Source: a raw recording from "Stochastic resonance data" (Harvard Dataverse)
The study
The depositors injected sine-wave or noise currents of different amplitudes into isolated rabbit sinoatrial node (heart pacemaker) cells under perforated-patch current clamp, with calcium imaging, to examine the role of stochastic resonance.

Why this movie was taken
It is one of forty calcium recordings; some may be repeat trials on one cell. The first 10 s (frames 1-250) are the movie's own baseline; white-noise current, listed as 31.25 pA, is injected through the pipette from 10 to 20 s (frames 251-500). This timing is from the protocol and consistent with the voltage trace, which is not shown. No drug is listed. Left: calcium indicator fluorescence (dye not recorded), grey, fixed contrast. Right: the same field as smoothed dF/F, black 0 to white 0.53, relative to each pixel's slowly varying 25th percentile; movement or focus shifts also show here. There are 500 frames of 40 ms, each averaging 4 camera frames at an inferred 100 per second. Pixel size is unknown. Contrast is set per movie, so brightness cannot be compared between movies. The stack may have been filtered in time. Straight horizontal steps or a fine background grid are probably camera artefacts. Other cells or debris may be in view.

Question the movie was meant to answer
Does the cell's calcium signal differ between the baseline and the noise period, and if so when, where and how?

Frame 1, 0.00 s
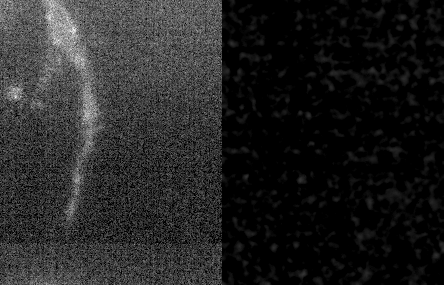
The subject is a pacemaker cell isolated from the rabbit sinoatrial node, a long, slender, gently curved cell that is broad at one end, where it leaves the field, and tapers to a fine tip at the other. From other work, such cells fire without outside drive through two coupled systems. At the surface membrane, HCN channels and then T- and L-type calcium channels depolarise the cell. Inside, ryanodine receptors on the sarcoplasmic reticulum release small local puffs of calcium late in diastole, which drive inward current through the sodium-calcium exchanger. The action potential then triggers release throughout the cell, and SERCA and the exchanger clear it. Some isolated cells are dormant, with only local releases too weak or poorly timed to reach threshold. White-noise current will later test whether small random voltage fluctuations can help such a cell cross threshold, or alter its existing rhythm.

At this moment, in baseline, the cell shows no calcium transient: its dye outlines the body, yet dF/F along it is no higher than the scattered background noise. That fits either a pause between beats or dormancy, and one frame cannot separate them. The fainter side strand and the round body nearby could be a neighbouring cell, a process or debris.

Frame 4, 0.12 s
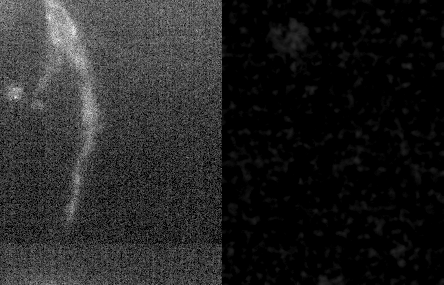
The cell may be starting to release calcium in its broad end. Along the body dF/F stays at the noise level through 0.08 s, then at 0.12 s a faint patch, probably below 0.1, spans the width of the broad part while the slender shaft and tip remain quiet. It is larger and more coherent than the background speckle and sits on the cell, so a real local rise is likely. It appears in only one frame, though, and slight movement of the cell edge could contribute.

If real, it is probably ryanodine receptors opening over a patch of sarcoplasmic reticulum, either as a late-diastolic local release or as the first stage of a transient or slower calcium wave. An action potential would be expected to raise calcium along the whole cell almost together, so spread into the shaft, and how fast, will help separate these. No noise current is listed yet, so this would be the cell's own activity.

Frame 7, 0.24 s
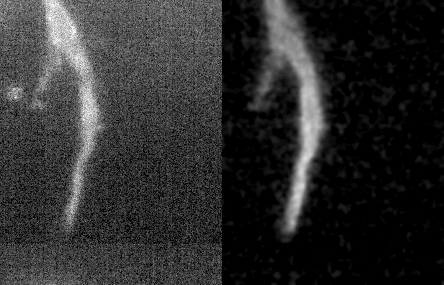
The cell fires a whole-cell calcium transient in baseline, so it is not silent and needs no injected noise for this beat. The doubtful patch at 0.12 s was real: by 0.16 s release has strengthened in the part of the broad end nearest the shaft, and by 0.20 s it fills the broad end and reaches the junction. In that same frame calcium also rises faintly along most of the shaft, well ahead of this front, and by 0.24 s the shaft is at roughly 0.3 dF/F or slightly more nearly to its tip.

That near-simultaneous rise is too fast for a calcium wave travelling down the shaft and fits an action potential opening L-type channels, which trigger ryanodine receptors throughout. The earlier local release probably helped reach threshold through sodium-calcium exchange current, but without the voltage trace the order is suggestive, not proof.

The side strand rises too, so it is probably a process of this cell or a coupled neighbour; the round body does not respond.

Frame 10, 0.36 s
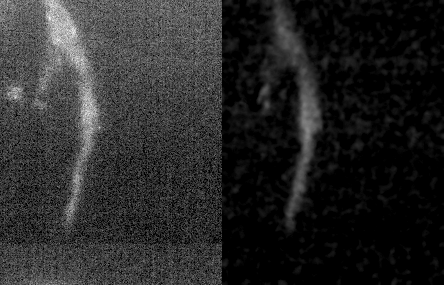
The cell reaches the peak of its transient and is now clearing calcium quickly. dF/F in the brightest part of the shaft reaches nearly the top of the scale, about 0.5, at 0.28 s. It is already lower at 0.32 s and down to roughly 0.15 by 0.36 s, still above rest. The near-simultaneous fall along the cell supports an action-potential-triggered release that ends everywhere together, with no wave front moving along the shaft. As L-type channels and ryanodine receptors close, SERCA presumably refills the sarcoplasmic reticulum while the sodium-calcium exchanger extrudes calcium. The exchanger's inward current can help early diastolic depolarisation.

The broad end led the beat but peaks lower, near 0.25-0.3, and then falls about as fast as the shaft, to roughly a third of its peak by 0.36 s. Its store may have been partly spent by the early release, or its thicker body may have less membrane per volume and more out-of-focus dye.

The side strand's tip shifts toward the shaft by 0.28 s, probably from a small contraction, so its residual edge signal may be partly movement.

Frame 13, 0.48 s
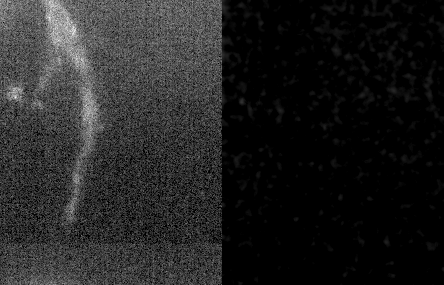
The cell completes clearance and enters diastole. By 0.40 s only patchy calcium, about 0.05 dF/F, remains in the broad end and mid-shaft. By 0.44 s the cell is essentially down to the noise, and at 0.48 s it shows no local release. The visible transient therefore lasted a little over a quarter of a second from the early rise near 0.16 s, with no after-release or wave. SERCA and the sodium-calcium exchanger are presumably returning calcium to the store and out of the cell, while ryanodine receptors recover before they can release again. This dye signal cannot show store refilling or the membrane voltage.

The distal shaft nears the noise before the mid-shaft, possibly because its thinner body gives more exchanger membrane per volume. The broad end, despite its lower peak, keeps a residue about as long as the mid-shaft. The side strand's signal also disappears, consistent with calcium recovery or relaxation from a small contraction.

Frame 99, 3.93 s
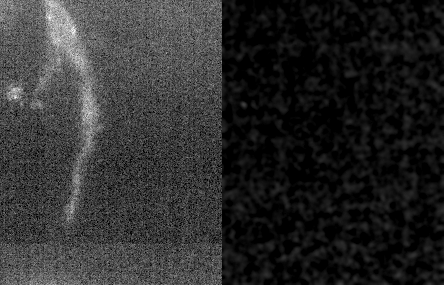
The cell is pacing itself steadily in baseline. Since the first transient it has produced seven more, 0.43-0.57 s apart, so no injected noise is needed. In every one the broad end releases before the shaft, by about 20-70 ms at half-rise. The latest is typical: a faint patch appears at the junction of broad end and shaft at 3.53 s, barely above the noise, then in the broad end at 3.57 s. By 3.61 s the whole cell is rising, the broad end ahead at about 0.2-0.25 and the shaft near 0.12. The brightest part of the shaft saturates by 3.69 s while the broad end stays lower, and only a trace remains at 3.85 s.

The repeated lead makes the broad end a preferred site of ryanodine receptor release, perhaps with better-loaded stores or denser receptors, though the first patch's exact site varies. Such local releases begin some 0.33-0.51 s after the previous beat. In other rabbit pacemaker cells the average timing of local releases closely predicts when the next action potential comes [PMC3695077]. Full recovery by 3.93 s implies that SERCA and the exchanger keep pace, with no residue building up.

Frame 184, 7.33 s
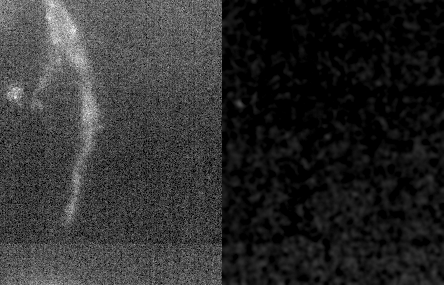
The cell is still pacing itself the same way late in baseline, with seven more beats 0.44-0.57 s apart, each again led by the broad end, by about 24-60 ms. In the last, the cell is quiet at 6.89 s and the broad end has begun releasing at 6.93 s. By 6.97 s it reaches about 0.2 dF/F, ending fairly abruptly at the junction, while the shaft is barely above the noise. The shaft then rises to its tip almost together and peaks at 7.05 s near the top of the scale. That jump again fits an action potential triggering release throughout rather than a wave creeping along.

The broad end rises only a little further as the shaft fires. Across these beats its peak tends to be lower when its lead is longer, and is lowest near 5.1 s, where the lead is longest. This favours ryanodine receptors there being already refractory, or their store partly spent; out-of-focus dye could lower every peak but would not vary with the lead.

Clearance is well under way by 7.13 s, leaves a trace in the shaft at 7.21 s and is complete by 7.29 s. Similar size, recovery and spacing from beat to beat suggest that store loading and calcium removal are stable, with no obvious run-down in baseline so far.

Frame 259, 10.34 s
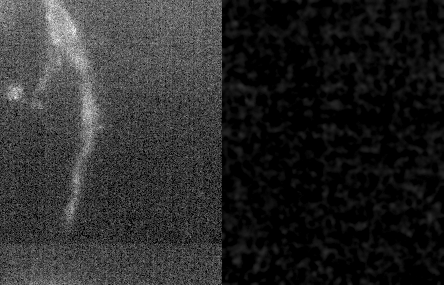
The cell begins another spontaneous beat just before the listed noise onset, so the noise did not start it. It is the sixth of this stretch, which keeps the earlier rhythm of 0.46-0.57 s and the broad-end lead in every beat. Local release appears in the broad end at 9.90 s and reaches about 0.15 dF/F at 9.94 s, with a barely visible patch in the upper to mid-shaft. By 9.98 s the whole shaft is rising almost evenly, again fitting an action potential that opens L-type channels and recruits ryanodine receptors throughout.

The peak and clearance fall in the first moments of noise but look like earlier beats: the shaft nears the top of the scale at 10.02-10.06 s, only a trace remains at 10.18 s, and the cell is quiet from 10.22 to 10.34 s. Noise therefore has no obvious immediate effect on release or removal by SERCA and the exchanger. Brighter signal along the inner curve of the shaft at 10.10 s may partly reflect contraction.

Any effect on diastolic depolarisation would show in the timing of later beats, which this one beat cannot test.

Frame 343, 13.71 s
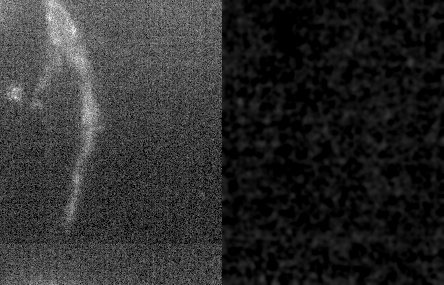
About a second into the noise the cell makes a local release that fails to trigger a beat. The first beats, near 10.5 and 10.9 s, come on time and still start in the broad end. From 11.30 to 11.42 s the broad end releases again, to about 0.15 dF/F. This is on schedule, some 0.37 s after the last beat, and about as strong as releases that led into baseline beats. Yet the signal dies away at the junction, the cell falls quiet, and the next whole-cell transient comes only at 11.69 s, after 0.76 s. Probably the exchanger's depolarising current did not bring the membrane to threshold, perhaps because injected current opposed it at that moment; without voltage this is a guess.

Four beats follow, at about 11.7, 12.3, 12.8 and 13.3 s, and none shows the usual lead: broad end and shaft reach half-rise within about 10 ms of each other. At 13.27 s, for example, the whole cell is already rising faintly together from a quiet state at 13.23 s. The injected fluctuations may be carrying the membrane to threshold before or without local ryanodine receptor release.

These four transients are smaller in the shaft, the 13.35 s peak by about a fifth against the baseline average, although a dip in overall brightness makes this uncertain. The last residue is now in the broad end, and clearance stays fast.

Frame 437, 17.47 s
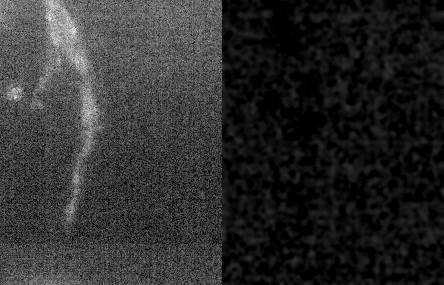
The cell goes on beating fully under noise, but local release and the whole-cell transient are loosely coupled. A weak release, about 0.1 dF/F, starts in the broad end at about 13.75 s, a normal delay after the last beat. It fades there while a faint signal moves into the shaft, reaching mid-shaft by 13.91 s, much more slowly than an action-potential rise. This looks like calcium-induced release passing between neighbouring ryanodine receptor clusters. The whole-cell beat comes only at 13.94 s, about 0.19 s after the release began, against 0.05-0.11 s in baseline, so the interval stretches to 0.66 s.

Six more beats follow, 0.44-0.61 s apart. The broad-end lead partly returns but stays short, at most about 20 ms at half-rise compared with 20-70 ms in baseline. Near 17.1 s, for instance, the broad end is at 0.11-0.15 at 17.07 s while the shaft is already rising faintly, and by 17.11 s the whole shaft has caught up or passed it. Noise, or a slow change in the cell, has therefore shortened rather than abolished local release as a lead-in.

The shaft still peaks at 0.35-0.5 in its brightest part and the cell is quiet by 17.35 s, so store refilling and clearance by SERCA and the exchanger look little changed.

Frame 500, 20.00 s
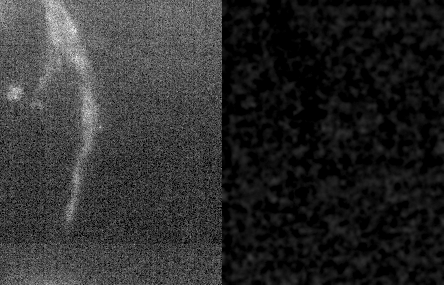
The cell again makes a local release that fails to trigger a beat, inside its longest pause. At 17.60 s calcium rises near the junction, spreads through the broad end to about 0.15-0.2 dF/F by 17.68 s, creeps into the upper shaft at 17.72 s and has almost gone by 17.80 s. The release came on schedule, about 0.5 s after the last beat, and was as large as those that led into baseline beats. Yet the whole-cell transient follows only at 17.93 s, an interval of 0.83 s. Release thus spread a short way as a slow wave without starting an action potential, as if membrane and calcium clocks had briefly come apart. Similar failed attempts occur in rabbit pacemaker cells given adenosine [PMC9730041], but no drug is listed here.

The last four beats, at 17.93, 18.46, 19.02 and 19.65 s, show almost no broad-end lead. In the final one, faint patches appear at 19.60 s in both the broad end and the mid-shaft, and by 19.64 s calcium has risen evenly to about 0.1 through body and side strand. That fits an action potential recruiting ryanodine receptors everywhere with little preceding local release.

The brightest shaft still reaches about 0.5 at 19.72 s, the last residue is in the broad end at 19.88 s, and the cell is quiet by 19.96 s. Release and clearance thus remain strong. Because the cell already paced itself, this was no test of rescue from dormancy.

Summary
This sinoatrial pacemaker cell paces itself throughout; the injected noise does not start it, but its rhythm and the start of its beats differ under noise. Probably each beat is an action potential opening L-type channels, which recruit ryanodine receptors. Calcium rises almost together along the shaft, peaks near 0.5 dF/F in its brightest part and clears within about a quarter of a second, presumably through SERCA and the sodium-calcium exchanger.

In all 20 beats peaking before 10 s, 0.49 s apart on average (0.43-0.57 s), the broad end releases first, by about 37 ms at half-rise (20-69 ms). This probably helps depolarise the membrane through the exchanger. One beat straddles noise onset and 17 follow, 0.57 s apart on average (0.43-0.83 s). From 11.7 s the lead averages only about 4 ms. Local releases at 11.3 and 17.6 s trigger no beat, and one at 13.75 s is followed by a beat only after a delay. None of the baseline releases detected failed. The cell is still beating at 19.72 s.

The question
Yes, in timing and in where beats begin. Under noise, intervals are about 17% longer on average and their variation rises from 8% to 19% of the mean. The first two noise intervals and leads look normal. Change starts about a second in, with the broad-end release at 11.3 s that dies out at the junction. The 0.76, 0.66 and 0.83 s intervals each contain a broad-end release that fails or is slow to recruit the cell, while from 11.7 s most beats start almost together along the cell. Excluding the two pauses with failed releases, intervals are still about 10% longer. Each transient stays complete and clears as fast. From 11.7 s shaft peaks are about 8% lower, but brightness drift makes that uncertain.

The movie answers this for one cell and one trial. Baseline shows no clear trend in interval or lead, which argues against slow run-down. Still, without voltage, a sham trial or a recovery period, noise cannot be proved the cause. Two other cells given weaker noise (25 pA) caution against generalising: one kept its rhythm and local lead, and the other already had local releases without a beat in its baseline.

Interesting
First, local release and beat seem to come apart under noise. The releases at 11.3 and 17.6 s came at the usual delay after the previous beat and at a size like those that led into baseline beats. Their calcium clock seems to have run on time while the membrane did not fire, perhaps because injected current was hyperpolarising then. I am confident the releases are real, not of their cause; two failures in 17 cycles against none in 20 could be chance. Align voltage and injected current to each release, and replay identical noise.

Second, the loss of the broad-end lead is clear, and fits beats being triggered at the membrane before local release builds up. The beat at 13.3 s was both early and leadless, but other leadless beats were late, so early triggering is not the whole story. When the lead is long the broad end peaks lower, as if its receptors were refractory or its store partly spent. Test with ryanodine, faster imaging and noise of other amplitudes.

Third, the releases at 13.75 and 17.6 s crept from the broad end into the shaft far more slowly than a beat spreads. This suggests calcium-induced release between neighbouring ryanodine receptor clusters, as proposed for rabbit pacemaker cells [PMC11592670]. Confidence is moderate. Image faster with a calcium-insensitive reference dye to exclude movement.

